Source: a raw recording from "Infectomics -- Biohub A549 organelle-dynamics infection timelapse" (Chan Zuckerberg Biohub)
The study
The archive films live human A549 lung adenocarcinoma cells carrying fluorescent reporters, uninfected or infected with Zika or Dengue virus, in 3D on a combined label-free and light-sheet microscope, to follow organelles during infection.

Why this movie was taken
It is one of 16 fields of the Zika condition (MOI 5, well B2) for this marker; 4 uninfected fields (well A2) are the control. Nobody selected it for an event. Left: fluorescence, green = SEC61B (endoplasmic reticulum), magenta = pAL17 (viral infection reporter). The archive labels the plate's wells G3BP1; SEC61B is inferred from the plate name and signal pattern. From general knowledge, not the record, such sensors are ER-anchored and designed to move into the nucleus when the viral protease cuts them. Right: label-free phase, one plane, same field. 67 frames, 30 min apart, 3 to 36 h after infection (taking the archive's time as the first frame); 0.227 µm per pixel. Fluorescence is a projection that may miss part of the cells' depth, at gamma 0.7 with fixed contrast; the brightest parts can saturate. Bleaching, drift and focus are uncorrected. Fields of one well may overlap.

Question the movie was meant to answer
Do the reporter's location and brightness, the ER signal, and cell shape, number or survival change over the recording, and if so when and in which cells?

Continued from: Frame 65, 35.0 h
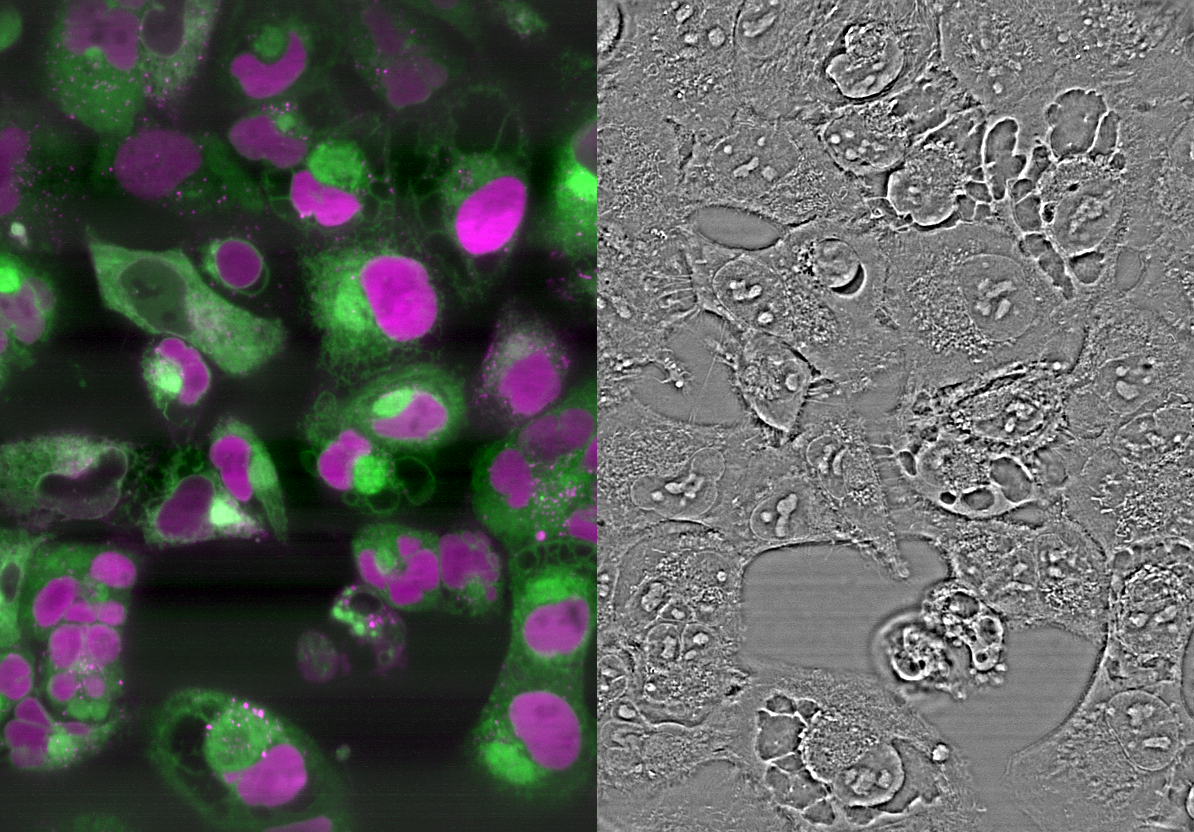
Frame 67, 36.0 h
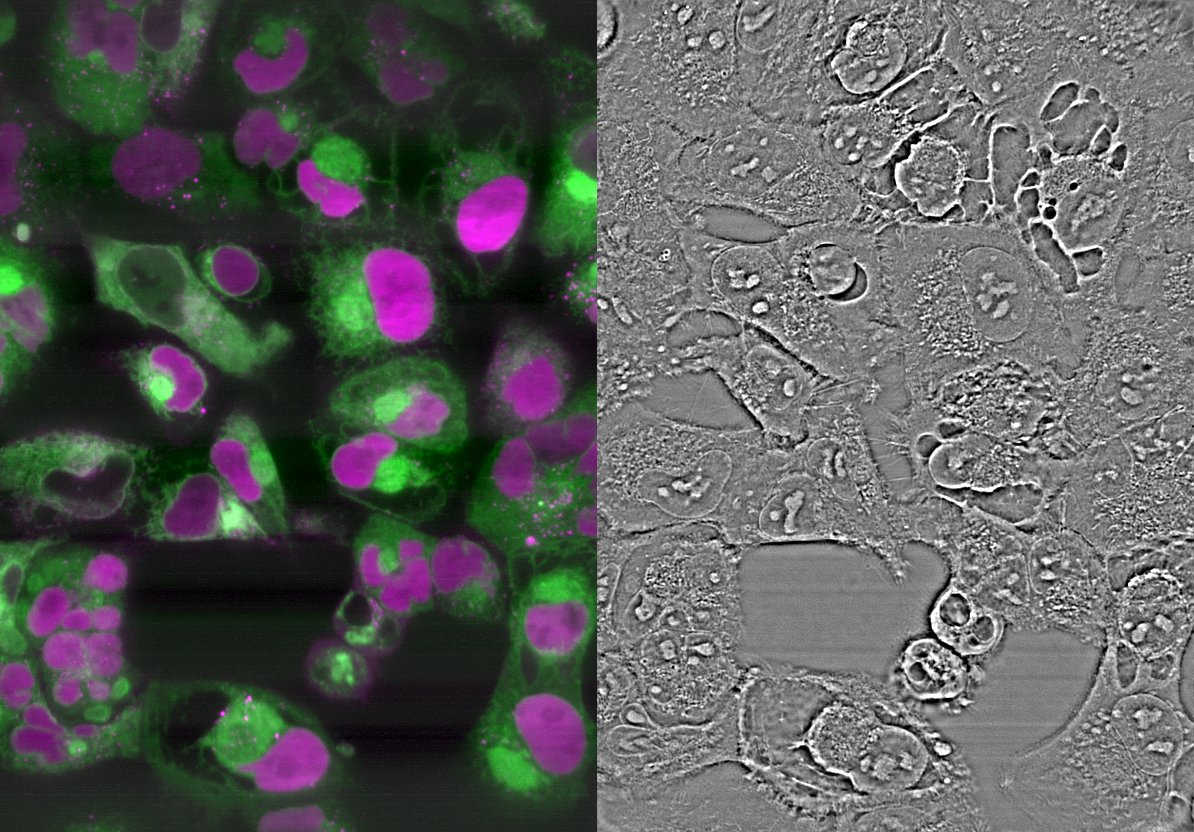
The round vacuolated cell has more likely divided than died. Its two ragged halves round up by 36.0 h into smooth, touching bodies, both holding SEC61B membrane and diffuse pAL17, and vacuoles remain. A blebbing division after prolonged mitosis would give this pair, but neither body has a clear nucleus, and large apoptotic fragments remain possible.

Vacuolation is still active. The bottom cell's partitioned vacuoles become one large space, probably by fusion, while the SEC61B-outlined vacuoles of the third trio cell flatten or merge, so they are dynamic rather than steadily growing. Among the fragmented nuclei, some rounded compartments contain SEC61B but little pAL17; they may be ruptured micronuclei invaded by ER.

The upper-right candidate stays strongly nuclear. By 36 h, ER masses, lobed nuclei and vacuoles are widespread, yet most cells survive. A few cells keep broadly spread ER and pAL17-poor nuclei, consistent with uneven infection or reporter expression. In uninfected fields filmed the same way, nuclei stay reporter-poor and neither compact ER masses nor such vacuoles were seen, which supports Zika as their cause. Lobed and compartmented nuclei do occur there, so those cannot be assigned to the virus.

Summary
Zika translates its polyprotein at the ER, and its protease should cut ER-anchored pAL17, freeing the reporter to enter the nucleus. From 3 to about 12.5 h, cells spread, migrate and divide, SEC61B stays mostly reticular, and mitosis empties and refills nuclei. The trio's largest nucleus gains pAL17 from about 8.5 h. From about 13 h nuclear pAL17 rises in several undivided cells, reaching two to nearly three times its 12 to 13 h level by 20 h, while others start later. SEC61B gathers into dense patches beside nuclei by about 16 h and compact masses by 18 to 20 h, often in an indentation, probably as remodelled replication-site ER; in Zika-infected HeLa cells such compartments also increase from 16 h (PMC10754076). Division continues until at least 31 h, sometimes sharing the SEC61B mass very unequally. From 29 to 29.5 h vacuoles swell, and by 36 h they surround several cells with intact nuclei. One vacuolated cell that had not divided since 3 h loses its nucleus at 31.5 h, stays round for about 3 h and becomes two bodies; a delayed division is likelier than death, but this is unresolved.

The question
The movie largely answers yes. The reporter moves toward nuclei: the area of bright, SEC61B-poor nuclear signal goes from almost none at 10.5 to 12 h to about 6% of the field by 30 h. In two uninfected fields measured the same way it stays at zero after 10.5 h. Compact ER masses and vacuoles were also not seen in three uninfected fields, so all three changes are probably caused by infection. They recur in another field of the Zika well, where some cells with almost no reporter also form masses and vacuoles, so a dark nucleus does not prove a cell is uninfected. Timing varies: one cell born at 11 h forms its mass only at about 31 h and then doubles its nuclear pAL17 by 35 h, while its sister keeps spread ER and a dark nucleus. Lobed and compartmented nuclei also occur in uninfected fields, so they are not specific. Divisions add cells, but movement across the field prevents a reliable count. Survival is high, with no certain death. Puncta dwindle too, but fading from bleaching could explain that. Depth, focus and reporter expression limit single-cell intensities.

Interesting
1. Unequal inheritance of SEC61B masses (21.5 to 23 h; 23.5 h; 31 to 32 h). If they contain replication sites, mitosis could create daughters with high and low viral loads. The asymmetry is fairly certain, the viral content is not. Stain double-stranded RNA and NS3 in tracked sisters, or use live viral RNA imaging.

2. Order of ER mass and reporter switch. In the late-switching cell the mass appears an hour or more before nuclear pAL17 clearly rises, whereas the largest trio nucleus brightens hours before its mass. Two cells cannot settle which comes first, and expression level or threshold may explain the difference. Time both events in many cells across fields, with an NS3 stain at the end.

3. Vacuoles around cells with intact, pAL17-bright nuclei (29 to 36 h). They suggest paraptosis-like ER swelling, known in Zika-infected cells (PMC6971992), or endosomal or macropinocytic vacuoles. The vacuoles are certain, but their faint SEC61B outlines leave ER origin only moderately likely. Add luminal ER, endosome and fluid-uptake markers, then film longer with a viability dye.

